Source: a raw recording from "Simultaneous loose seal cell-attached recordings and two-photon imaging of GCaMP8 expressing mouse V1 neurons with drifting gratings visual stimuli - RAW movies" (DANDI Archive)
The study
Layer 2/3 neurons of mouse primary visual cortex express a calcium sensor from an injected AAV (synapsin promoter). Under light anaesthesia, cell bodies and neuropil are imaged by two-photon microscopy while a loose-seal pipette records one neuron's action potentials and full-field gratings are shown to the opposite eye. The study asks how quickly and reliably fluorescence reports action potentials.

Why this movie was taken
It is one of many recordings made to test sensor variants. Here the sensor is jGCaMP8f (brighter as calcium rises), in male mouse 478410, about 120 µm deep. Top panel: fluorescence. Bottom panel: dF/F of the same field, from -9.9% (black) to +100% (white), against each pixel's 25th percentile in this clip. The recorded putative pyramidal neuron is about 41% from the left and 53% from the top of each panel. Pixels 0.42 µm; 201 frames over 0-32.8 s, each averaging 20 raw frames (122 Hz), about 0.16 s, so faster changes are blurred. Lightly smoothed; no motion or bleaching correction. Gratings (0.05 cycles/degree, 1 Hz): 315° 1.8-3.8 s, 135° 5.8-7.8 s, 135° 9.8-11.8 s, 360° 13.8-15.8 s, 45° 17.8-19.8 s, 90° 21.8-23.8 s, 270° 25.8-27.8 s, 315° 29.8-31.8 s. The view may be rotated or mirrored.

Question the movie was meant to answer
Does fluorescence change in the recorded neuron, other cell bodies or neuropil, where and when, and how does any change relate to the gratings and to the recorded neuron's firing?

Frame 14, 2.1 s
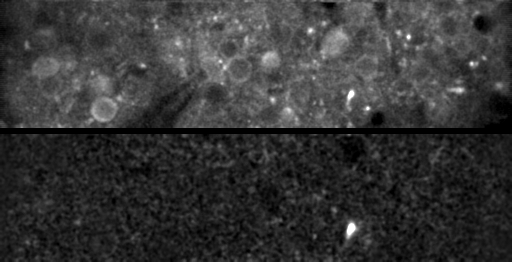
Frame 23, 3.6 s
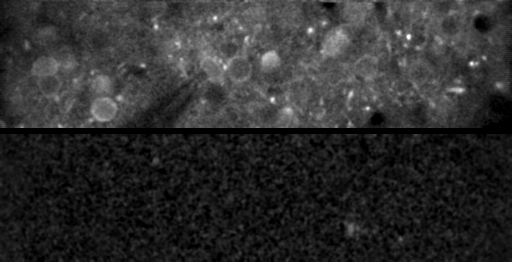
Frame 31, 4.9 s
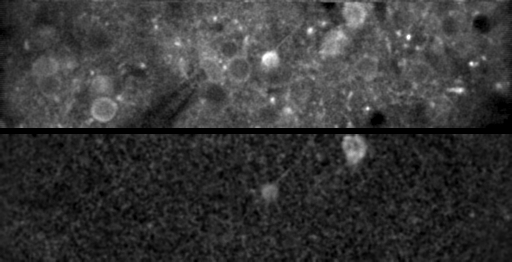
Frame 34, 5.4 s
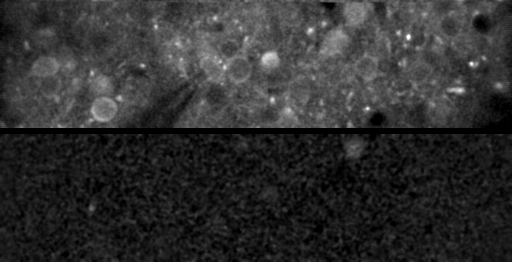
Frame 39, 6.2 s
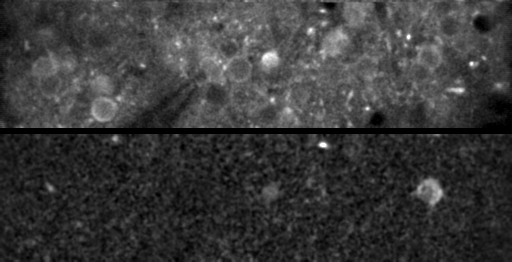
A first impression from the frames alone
One neurite follows the 135°/315° axis in four of four presentations while most somata do not. Seen and measured in the notes: mean dF/F is 69, 20, 37 and 27% in the 315°, 135°, 135° and 315° gratings and at most 3% in the other four. Within gratings it often rises in two bouts about a second apart. Opposite directions on one axis suggest orientation rather than direction tuning; bouts near the 1 Hz drift rate suggest phase modulation. Inference: it may be an axonal bouton (local, thalamic only if infected there, or long-range) or a locally activated dendritic segment, carrying tuned input into a field whose somata look weakly driven. The element was picked after looking, was faintly active before the first grating, and fired once at 3.9 s.

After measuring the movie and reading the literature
One tiny nerve fibre responds to one orientation
In a mouse's visual cortex, one fibre about 2 by 3 micrometres lit up in four of four showings of stripes moving along one diagonal axis and in none of four showings of other directions, as orientation-tuned axon endings are already known to do.

One small process in the lower right-centre neuropil of mouse V1 brightened in 4 of 4 gratings drifting along the 135°/315° axis and 0 of 4 others. What could not be tested: a full tuning curve, interleaved repeats, a 122 Hz trace or a z-stack. Only one orthogonal grating was shown, and the four null gratings came in a row.

The responses were 86 (clipped, a lower bound), 27, 53 and 35%, against at most 1.8% elsewhere, and local-background subtraction changed little. The shape stayed in place and in-plane movement was minute. It was chosen after looking, but among 246 active elements it had by far the largest margin; under a stricter rule 2 of 227 passed, where other groupings gave almost none. The display cannot explain this: a fixed contrast, a fixed baseline and 20-frame averaging treat all eight trials alike. They do clip the largest response and blur fast timing. This is a single optical plane, so axial shift is not fully excluded.

Several results count against a simple account. The neurite was weakly active 0.3 s before the first grating. The wider field also responded more in the first three preferred gratings than in three of the four null ones. However, 105 of 244 other elements rose at 45° while the neurite stayed silent, and only 5 rose in the last 315° grating while it responded. The suggested 1 Hz phase locking is not supported: other frequencies were as strong.

In other movies, a spot with 4 of 4 same-axis trials above the rest survived background subtraction in 3 of 5, one narrowly and only one on this axis. That one stayed nearly silent at 180° between preferred trials. One movie had only a chance-level spot and one none.

The likeliest account, inferred, is an orientation-selective axonal varicosity. A dendritic segment remains possible, and whether the source is local, thalamic or feedback is untested. Two spots 20 and 27 µm away share the preference, but weak residual correlation does not show one axon.

The source-paper passages read report soma tuning and use neuropil as a correction. Orientation-selective boutons in superficial mouse V1 are well documented; the nearest paper opened is PMC8572142, with PMC8918919. What is left is one further clean example of a known phenomenon.

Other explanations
1. Dendritic segment or local dendritic event. For: elongated, tapering, haze to one side. Against: none of 11 hand-placed soma ROIs shares the pattern, but dendrites of cells outside the plane are not excluded. About 30%.
2. Slow state or field-wide responsiveness. For: the four null trials are consecutive, and the field responded widely in the first three preferred gratings (152, 67, 135 of 244 other elements up >5 points) but little in three of four null ones (5, 21, 14). Against: at 45°, 105 of 244 rose while this neurite stayed at 0.7%; in the last 315° grating only 5 rose while it responded 34%. In 15986860 a spot of this kind was near silent at 180° between preferred trials. About 10%.
3. Motion or focus. In-plane excluded; axial not directly measurable, proxies mostly against. About 3%.
4. Post-hoc selection. Real, but the effect is an outlier. <3%.
5. Simple-cell-like 1 Hz modulation: neither shown nor excluded.

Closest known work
Nearest: PMC8572142 (opened, passages): 40,008 putative dLGN boutons in V1 at 50-400 µm, many selective for two opposite directions (gOSI >0.5), grouped into axons by correlation. Same: bouton-sized regions at this depth, drifting gratings, one-axis tuning. Differs: identified thalamic axons, awake mice, full tuning. What is left as new here: only one further example with jGCaMP8f under light anaesthesia, of unknown origin. PMC8918919 (opened): orientation-selective LPN and LGN boutons in V1, including layer 2/3. PMC5519560 (opened, passages): neuropil patches discriminate gratings; aggregate, not single processes. PMC6879601 (opened, passages): dendrite ablation and orientation tuning; no single-neurite comparison read. PMC9360921 and PMC10703439 (not opened; a check listing): in vivo imaging of synaptic inputs or spines.

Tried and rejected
1 Hz locking: no selective peak. In-plane motion: rejected. Local haze as the source: rejected by background subtraction. Pure field-wide responsiveness: contradicted by the 45° and last 315° gratings, though it does favour three of the four preferred trials. One axon linking the spots: undecided. Loose search rule: poor discriminator, up to 35 passes for other groupings. Many loose passes in 15986827: mostly shared activity, not counted. An earlier draft put the co-tuned spots at '11 px or more' away; they are 20 and 27 µm away. Soma claim: 0 of 11 hand-placed ROIs followed the axis, two fired strongly mostly outside it; some ROIs may be slightly misplaced. The recorded neuron fired no spikes in the clip, so no relation to its firing can be tested.

